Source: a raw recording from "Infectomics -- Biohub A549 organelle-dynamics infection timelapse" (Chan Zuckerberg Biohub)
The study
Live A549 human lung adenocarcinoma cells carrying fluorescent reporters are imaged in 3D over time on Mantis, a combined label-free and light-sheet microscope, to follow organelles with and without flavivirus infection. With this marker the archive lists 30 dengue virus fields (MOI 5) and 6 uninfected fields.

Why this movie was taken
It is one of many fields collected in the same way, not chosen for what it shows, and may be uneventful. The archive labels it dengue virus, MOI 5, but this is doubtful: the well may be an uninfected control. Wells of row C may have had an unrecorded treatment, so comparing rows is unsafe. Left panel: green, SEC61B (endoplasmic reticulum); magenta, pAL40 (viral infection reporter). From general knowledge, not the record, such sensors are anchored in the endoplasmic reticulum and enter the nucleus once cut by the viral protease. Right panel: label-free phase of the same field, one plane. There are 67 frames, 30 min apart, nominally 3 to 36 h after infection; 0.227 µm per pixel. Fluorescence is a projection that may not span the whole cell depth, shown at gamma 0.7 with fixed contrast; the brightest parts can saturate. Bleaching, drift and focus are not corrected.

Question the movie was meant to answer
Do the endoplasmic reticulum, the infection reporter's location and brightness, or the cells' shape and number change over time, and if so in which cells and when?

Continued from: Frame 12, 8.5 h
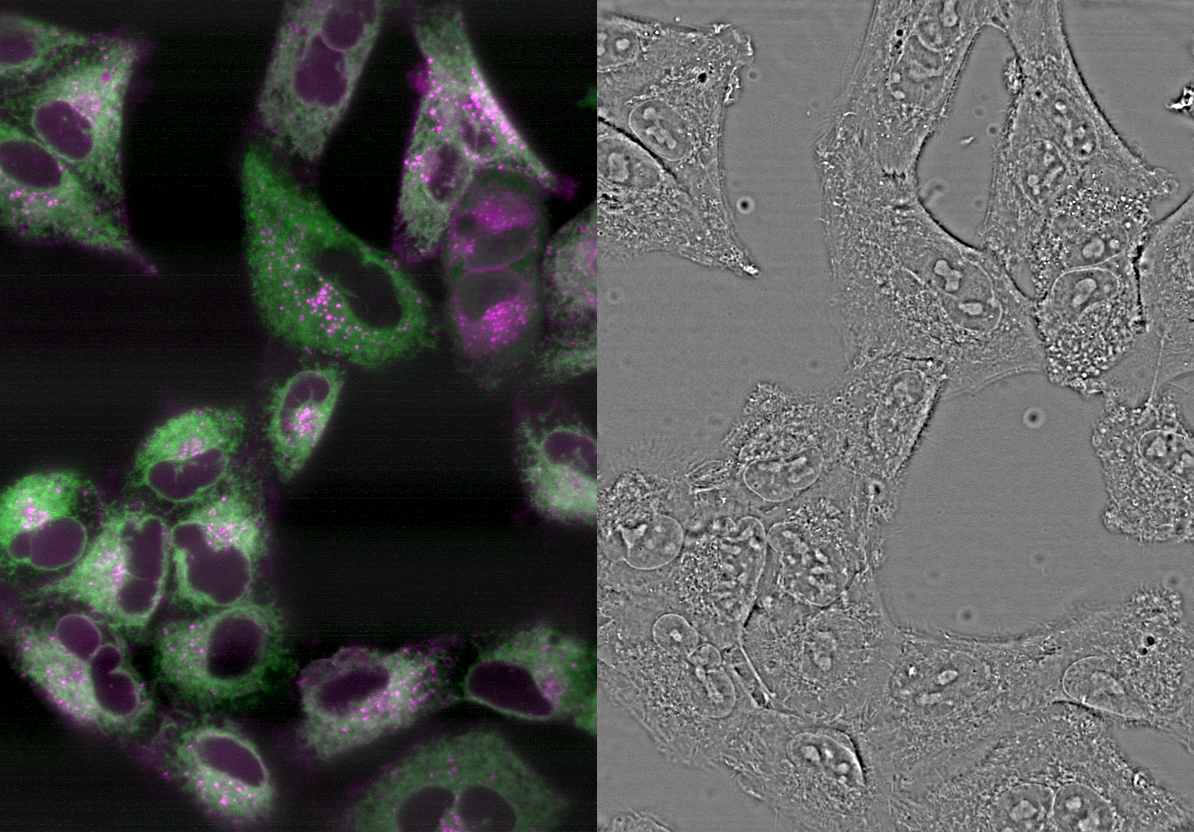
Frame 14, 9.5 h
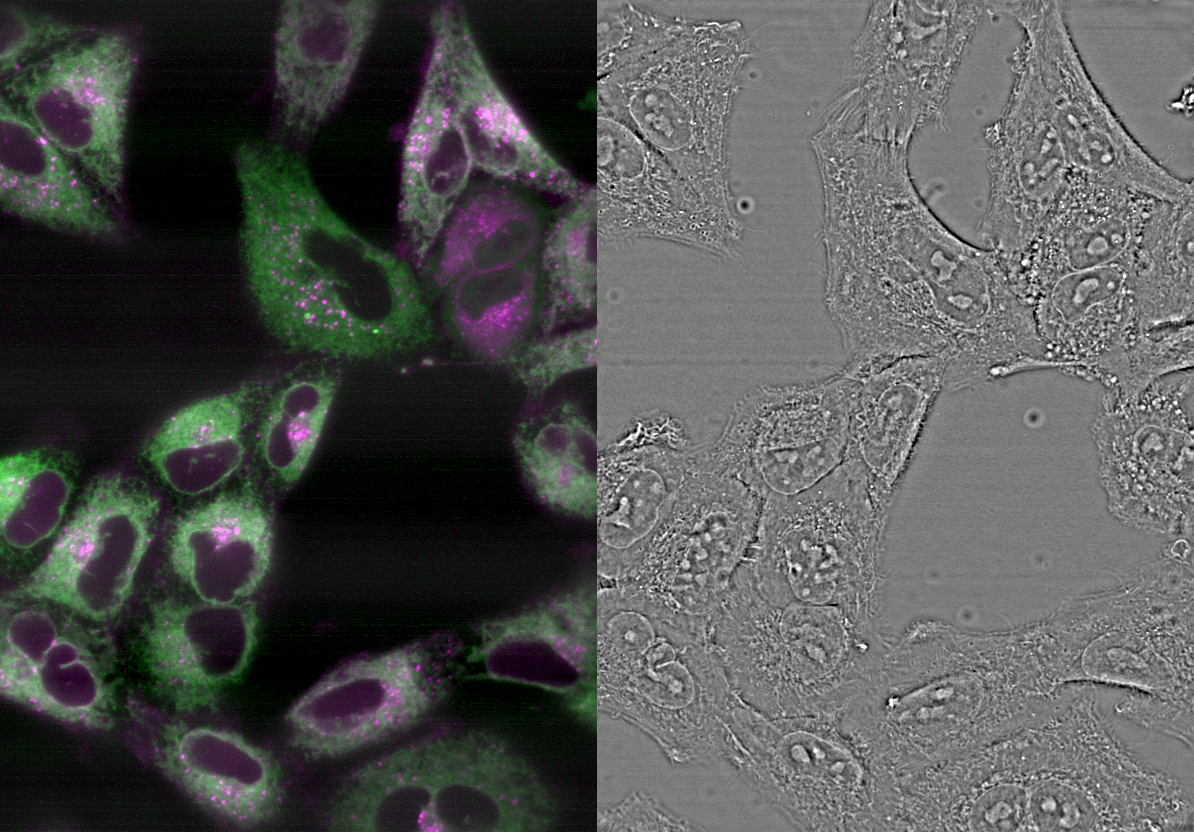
The cells are still in interphase and remodelling their shape and contacts. In the upper-left island, the pointed tail has pulled back into the body, as expected when rear adhesions release, which supports the earlier reading of polarised movement. By 9.0 h a cell that entered beside the reporter-rich pair, on the side away from the new daughters, has sent a thin, ER-filled process beneath the pair. At 9.5 h phase still shows the process, but SEC61B and reporter have gathered into two beads near its tip with little signal between them, so ER was probably trapped there as the process thinned.

In the lower group, the cell with the smooth oval nucleus has moved against its neighbour. The far-left partitioned nucleus has become more upright and less indented. The central right-hand daughter's nucleus has pinched into two lobes around its still-compact puncta cluster; centrosome-directed forces may shape both.

No cell divides, no nucleus clearly gains reporter, and the ER keeps its normal network, so infection remains unsupported.

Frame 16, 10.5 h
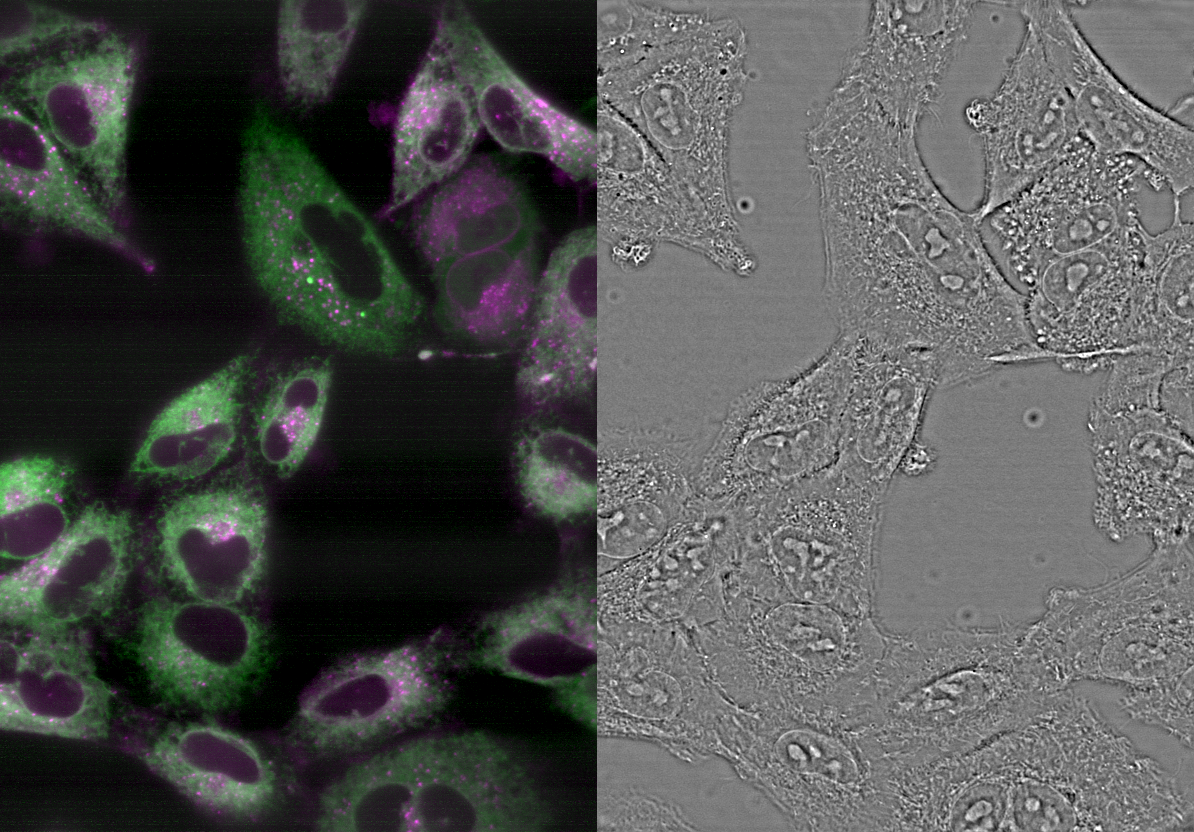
The cells remain in interphase and are crawling apart rather than dividing. The two newest daughters, which had come back together, have separated: a cleft opens by 10.0 h, and by 10.5 h their nuclei are well apart and the left daughter has drawn out a point against the reporter-rich pair. In the upper-left island, the corner that had retracted has formed a tapered tail again, so its edge probably cycles between adhesion and release.

The process beneath the reporter-rich pair now ends in one bright bulb containing SEC61B and reporter, joined to the cell by a beaded strand; some ER probably collects there as the strand narrows. By contrast, the protrusion beside the left new daughter carries reporter with little SEC61B, again suggesting a non-ER reporter pool.

The central right-hand daughter's puncta have spread between its nuclear lobes. The reporter-rich pair's cytoplasm has dimmed without nuclear gain. In U2OS cells with a sensor of this kind, dengue-driven nuclear entry began at about 8 h (PMC9640912); there is no sign of it here.

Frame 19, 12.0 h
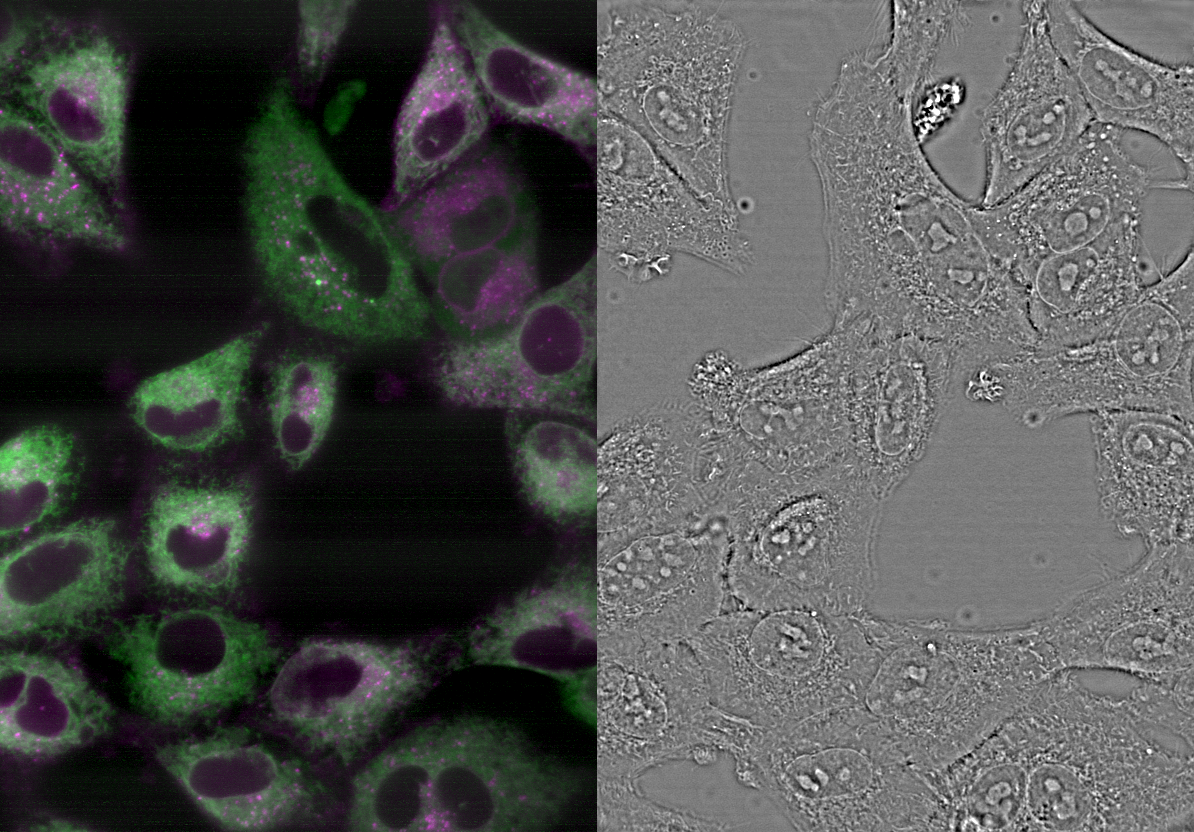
The cells remain in interphase, probing and moving into open ground. Ruffle-like folds appear and vanish within a frame or two at several free edges. They carry faint reporter but almost no SEC61B, so reporter probably also sits in plasma membrane or cytosol where ER does not reach. The cell that entered beside the reporter-rich pair has crept forward beneath them; its thin process lasts until 11.5 h, and by 12.0 h the cell's broad front occupies that place, probably having absorbed it. In the upper-left island, the tail retracts by 11.5 h and a wider edge replaces it.

In the lower group, the smooth oval nucleus becomes round by 11.5 h, while its kidney-nucleus neighbour keeps puncta in its notch and turns compact.

A dense, SEC61B-positive body with little reporter arrives by 11.0 h beside the central upper cell, probably a dead-cell remnant from elsewhere, since no tracked cell disappears. No nucleus clearly gains reporter, and the ER network remains normal.

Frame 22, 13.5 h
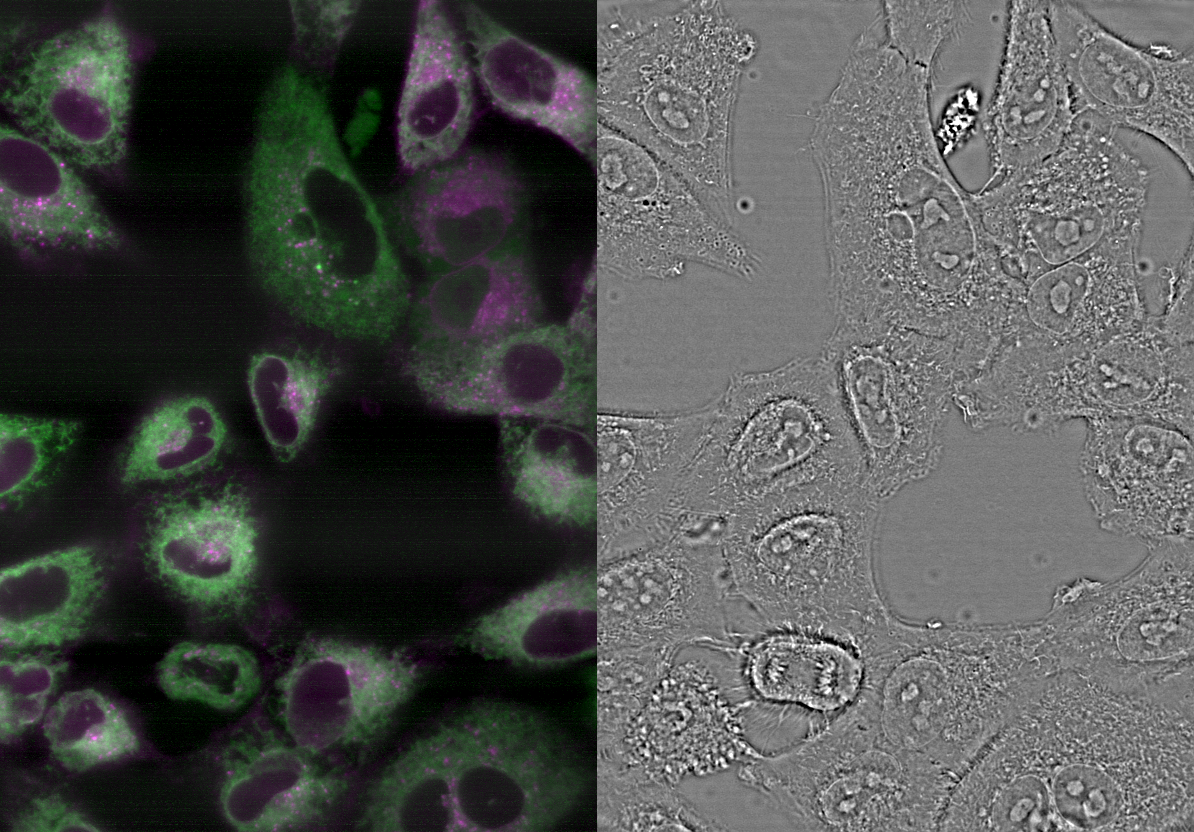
Division has resumed in the lower group, with two neighbouring cells in mitosis about half an hour apart. The far-left cell with the partitioned nucleus had rounded up by 12.5 h, its chromosomes in a metaphase-like plate and its reporter puncta around the spindle region. By 13.0 h it had become two daughters whose lobed nuclei were again rimmed by SEC61B, so envelope rebuilding is quick but uneven. Its neighbour with the round nucleus lost its envelope by 13.0 h, when SEC61B formed curved sheets around the spindle region. At 13.5 h phase shows two parallel chromosome sets inside an ER ring, indicating anaphase. Its earlier rounding and compaction may have been preparation for mitosis.

The right-hand central daughter's two lobes have rejoined into one curved nucleus, so that pinching was reversible, while the left-hand nucleus has folded around its own puncta. Reporter still stays out of interphase nuclei, and these sixth and seventh mitoses show ongoing proliferation without evidence of infection.

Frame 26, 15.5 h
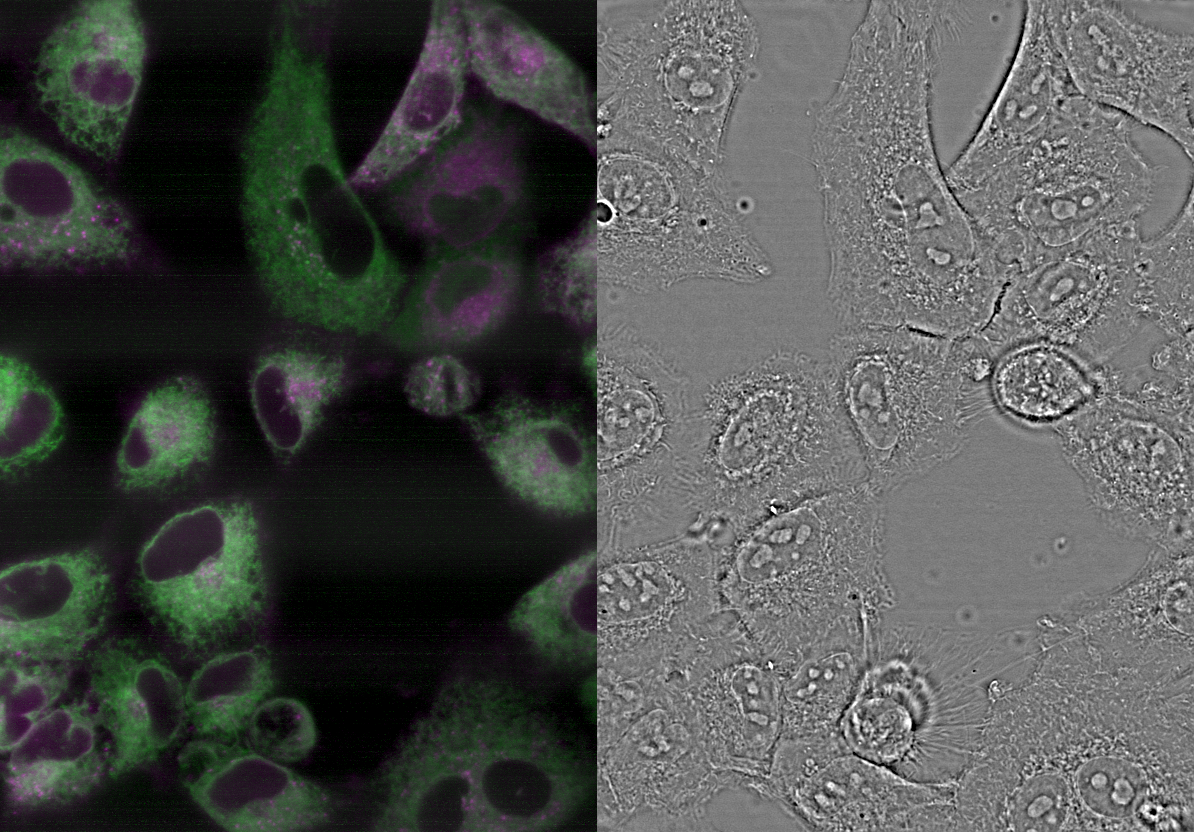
The population is still dividing. The anaphase cell formed two daughters with SEC61B-lined nuclei by 14.0 h, and these have since flattened, their nuclei enlarging as in early G1. By 15.5 h two more cells have rounded within half an hour. The cell beneath the reporter-rich pair, stretched out at 15.0 h, is a ball with a dark band through its SEC61B signal, perhaps a metaphase plate. In the lower group, the new daughters' right-hand neighbour has retracted onto long fibres; its irregular upper lobe leaves division likely but not certain.

The far-left daughters' nuclei look strongly multilobed, which could reflect uneven chromosome segregation or unfinished envelope repair. By contrast, the kidney-shaped nucleus has opened into a smooth oval.

In the top-right cell, reporter now overlies the nuclear position, but SEC61B does too, so overlying cytoplasm is likelier than nuclear entry. The upper-left cell's peripheral ER shows wider meshes, perhaps from thinning; alone, this is not evidence of infection. The SEC61B-positive remnant has gone, consistent with loose debris.

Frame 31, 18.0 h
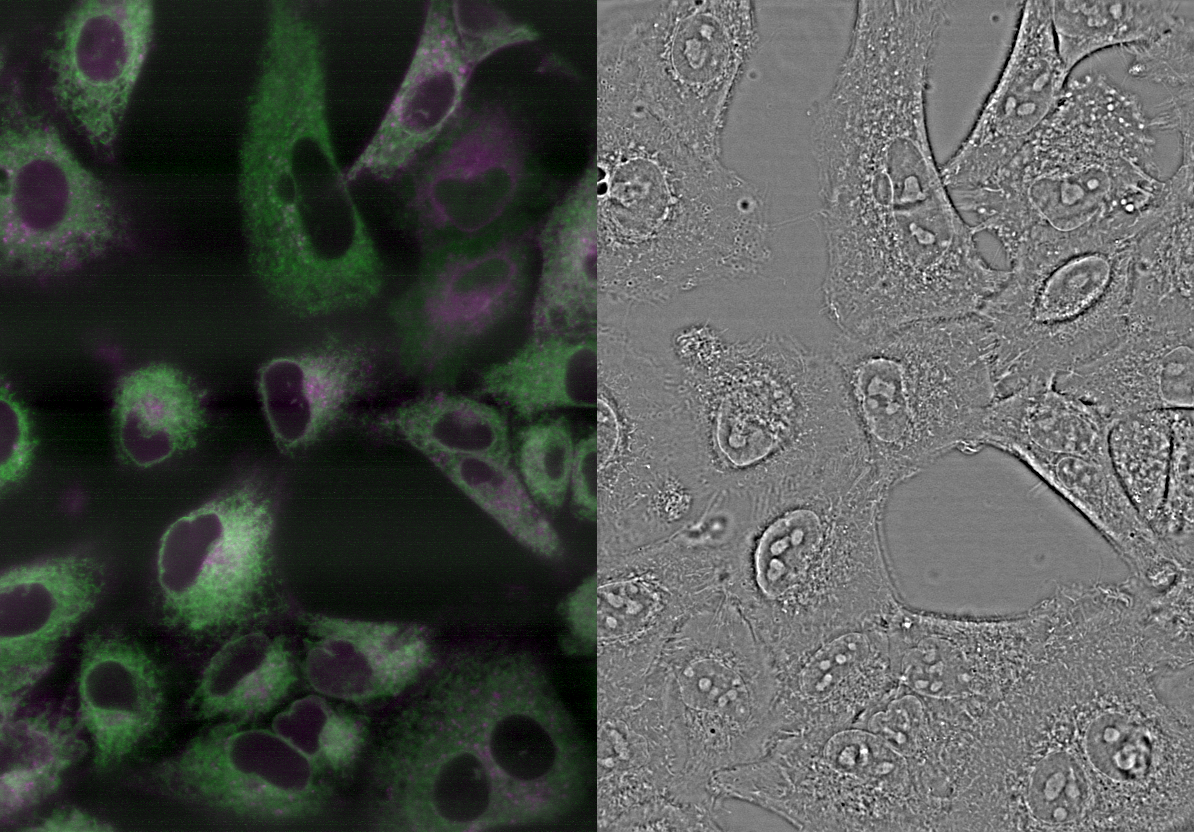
The population is still proliferating, with three divisions completed. The ball beneath the reporter-rich pair split by 16.0 h, confirming its dark band as a metaphase plate. Its daughters flatten by 17.0 h and line the gap's edge, their SEC61B-rimmed nuclei clear by 17.5 h. The lower-group cell also divided by 16.0 h, settling my doubt. Its daughters keep notched nuclei beside dense ER, perhaps because the envelope reformed around an uneven chromosome mass. The cell right of the gap then lost its nuclear outline, rounded by 17.0 h, pinched at 17.5 h and by 18.0 h formed two narrow daughters with rimmed nuclei.

In the top-right cell, a darker nucleus has emerged, supporting overlying cytoplasm over nuclear entry. Reporter now overlies the lower reporter-rich cell's nucleus, but its weak SEC61B makes overlap hard to exclude. The upper one's nucleus stays dark, though refractile granules, perhaps lipid droplets or vacuoles, have appeared at its periphery. Infection remains unsupported.

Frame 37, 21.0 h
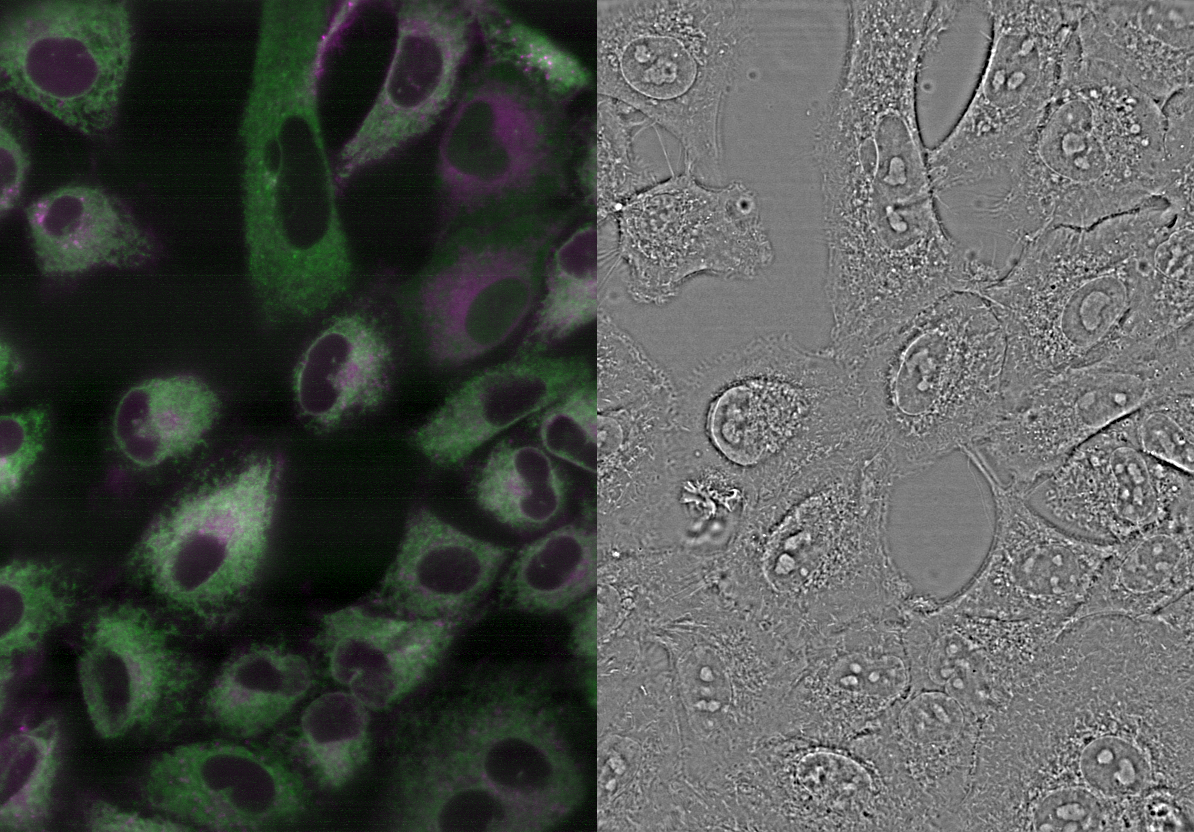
The cells are dividing at the margins of the field while others close the gap. In the upper-left island, the lower cell divides: still spread at 20.0 h, it is drawn up on retraction fibres at 20.5 h, with its envelope gone, chromosomes gathered in the ER-free centre and puncta around them, and at 21.0 h two cells with rimmed nuclei occupy its place. A left-edge cell loses its envelope at 18.5 h and has a rebuilt daughter nucleus by 19.0-19.5 h, and a right-edge cell rounds at 19.5 h and is spread again by 21.0 h; both probably divided, but they lie partly out of view.

The two daughters along the gap have crawled down its right side since 18.0 h; by 20.0 h the rear one trails a pointed tail, which shortens as it catches up, as expected when rear adhesions release. In phase, the opening shrinks to about 370 µm², under half its 18 h area.

The right-hand central nucleus pinched at 19.5-20.0 h and rejoined by 21.0 h around its puncta, again reversibly.

The lower reporter-rich cell has flattened, and its nucleus is now clearly darker in reporter than its cytoplasm, so the earlier overlap was probably overlying cytoplasm. Infection remains unsupported.

